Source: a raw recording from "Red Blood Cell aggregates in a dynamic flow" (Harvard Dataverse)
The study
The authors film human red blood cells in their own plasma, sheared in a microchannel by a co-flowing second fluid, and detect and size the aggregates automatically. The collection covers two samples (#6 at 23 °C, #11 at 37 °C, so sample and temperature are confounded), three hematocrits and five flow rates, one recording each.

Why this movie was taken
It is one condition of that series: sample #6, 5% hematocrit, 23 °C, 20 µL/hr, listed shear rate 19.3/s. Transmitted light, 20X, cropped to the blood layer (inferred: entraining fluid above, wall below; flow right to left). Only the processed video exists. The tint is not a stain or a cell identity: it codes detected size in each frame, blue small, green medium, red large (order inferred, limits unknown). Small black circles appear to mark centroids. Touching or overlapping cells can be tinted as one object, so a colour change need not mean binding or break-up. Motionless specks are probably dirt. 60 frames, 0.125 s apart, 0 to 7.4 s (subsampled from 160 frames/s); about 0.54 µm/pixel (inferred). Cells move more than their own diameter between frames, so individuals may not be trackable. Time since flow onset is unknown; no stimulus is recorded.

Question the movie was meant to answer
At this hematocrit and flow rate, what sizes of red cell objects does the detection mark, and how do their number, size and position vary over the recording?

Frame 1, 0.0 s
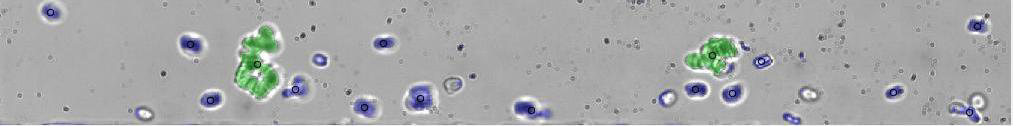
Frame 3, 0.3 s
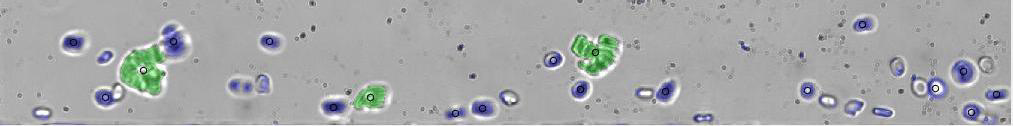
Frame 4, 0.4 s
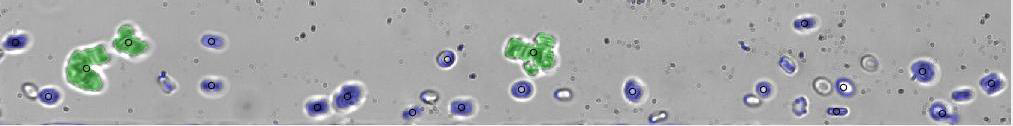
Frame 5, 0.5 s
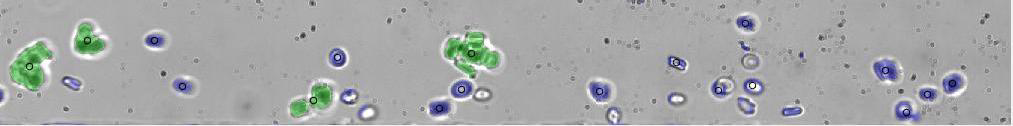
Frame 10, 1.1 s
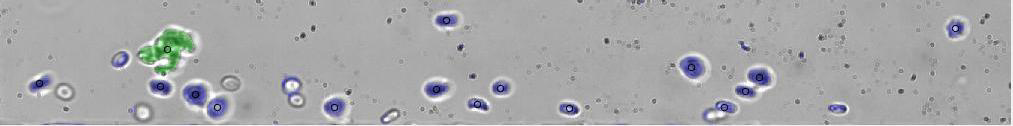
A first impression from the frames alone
Far fewer cells in view than 5% hematocrit predicts. Frames: about 10-30 objects are visible at a time, including unmarked rings and several multicellular bodies, so probably tens of cells up to about a hundred; most of the area is clear plasma. Established: human red cells are about 90 fL, so 5% means about 5.5e-4 cells per µm³. Inference: a field about 510 µm by 63 µm, at the 60 µm depth described in the companion study, should hold roughly 1,000 cells and be nearly covered in projection. Even a 10 µm visible depth would give well over 100. The local concentration therefore looks several-fold to over ten-fold low. Settling upstream, uneven entrance into the layer, dilution by the second fluid, or a wrong scale or label are candidates. This would lower the collision rate and could alone explain why no capture was seen.

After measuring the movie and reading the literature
Blood layer appears emptier than its label
In all 58 usable frames of one recording labelled 5% red cells by volume, cells cover less of the view than that label predicts for a 60 µm deep layer; the cause was not tested, but the authors themselves write that at 5% the aggregates were few and sometimes got stuck at the entrance.

First, what could not be tested: the depth that cells occupy, the hematocrit at inlet or outlet, and a second 5% movie. The cause of any shortfall is therefore inferred.

What is seen is a sparse field. A 5% suspension of red cells filling a 60 µm channel should cover about 31% of the view as 8 µm bodies and up to 63% as single cells. In 58 of 58 usable frames the coverage is lower: 7.0% by cell bodies (2.9-10.3%) and 20.6% when every halo is counted (11.8-27.6%). That corresponds to a hematocrit of 0.6-1.0% by bodies and 3.1% at the most permissive. The first reader's tens of cells up to a hundred is plausible; a generous estimate is 181, against about 1,240 expected in the crop. 'Nearly covered' and 'over ten-fold' are the strong end of the range.

Could the processing have made this? Projection and mask choice can change the size of the deficit from 8x to 1.6x, and a populated depth of 12-37 µm would remove it. The narrow spread of focus among 481 isolated objects leaves that open. Frame splices do not matter, and gaps between cells are optically flat. Subsampling in time does not affect coverage; the authors' crop includes some cell-free fluid, worth about 1.5x.

Relative load depends less on depth. At the same flow and sample, the 10% movie carries 5.1x the load of the 5% movie by both masks, where 2x is labelled. This is one movie each. Absolute values in the denser movies scatter on both sides of nominal, and one 15% movie reads 29%, so they should not be read as calibrated hematocrits.

The likeliest cause is loss or delay upstream. The companion paper defines hematocrit at the feeding-tube entrance, reports local variation, and says that at 5% aggregates were 'so few and they sometimes would get stuck in the entrance or suddenly get released'. Settling in a syringe is known to lower delivered hematocrit (PMC9229591). Against settling alone, the slower 10% movie is denser, not sparser.

Whether low concentration prevented captures was not tested. The finding is real as an observation, its size is uncertain, and the authors already describe it in words. What remains is a caution: these labels are feed values, not concentrations in view.

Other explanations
1. Cells fill, or are visible in, only part of the depth. FOR: a depth of 12-37 µm restores 5%; focus spread is narrow; depth of field is 4 µm; the speed gradient across most of the layer is about 2.5-8 per s, below the listed 19.3 per s, as near the floor, although the lowest band alone gives about 30 per s. AGAINST: gaps are optically flat. If cells simply lie on the floor the depth average is still low. About 25%.
2. Wrong scale. FOR: the companion paper's 0.2 and 0.27 µm/pixel and 487 µm field do not agree. AGAINST: small bodies are 19 px, about 10 µm. About 5%.
3. Dilution by PBS, or the upper strip not being blood. Accounts for about 1.5x of the reader's deficit; little else expected in laminar flow. About 5%.
4. Faahraeus effect or wall exclusion: tens of percent, not several-fold (established knowledge). About 3%.
5. Mislabelled or badly mixed sample; the authors checked by centrifugation. About 7%.

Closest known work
Nearest: PMC6053157 (opened), same laboratory and apparatus and apparently the same series. It already says that 5% videos held few aggregates with entrance sticking and that local hematocrit varied. Left as new: only a rough size of the shortfall in one movie and the 5x against 2x contrast with the 10% movie.
PMC9229591 (opened): settling in a horizontal driving syringe lowers the hematocrit reaching a co-flowing microchannel, at times to cell-free diluent. Same kind of effect; higher hematocrits, some dextran suspensions, intensity rather than counts.
PMC9219653 (opened, keyword passages only): optical hematocrit in microchannels; not a test of upstream loss.
PMC9312500, PMC5620946 (search abstracts only): settling-driven hematocrit change during delivery.

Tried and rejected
Object counting in dense movies merged whole fields. The volume estimate inflates merged bodies (10% Q20 gave 1,207 cells, 5.4%, which is not low). My earlier statement that 10% Q20 is 2-3x low is withdrawn: masks give 2.3% to 15.6%, on both sides of nominal. My earlier statement that both 15% movies reach roughly nominal is also withdrawn: 8.4-29% depending on mask, chord and movie. Earlier cross-movie values mixed two background rules; a check repeats them with one. Permissive masks saturate in dense movies. Opening another 5% movie was refused. Near-wall speeds had weak correlation, and the 15H_Q35 top band locked on dirt. A first duplicate test ran out of memory, redone in a check.

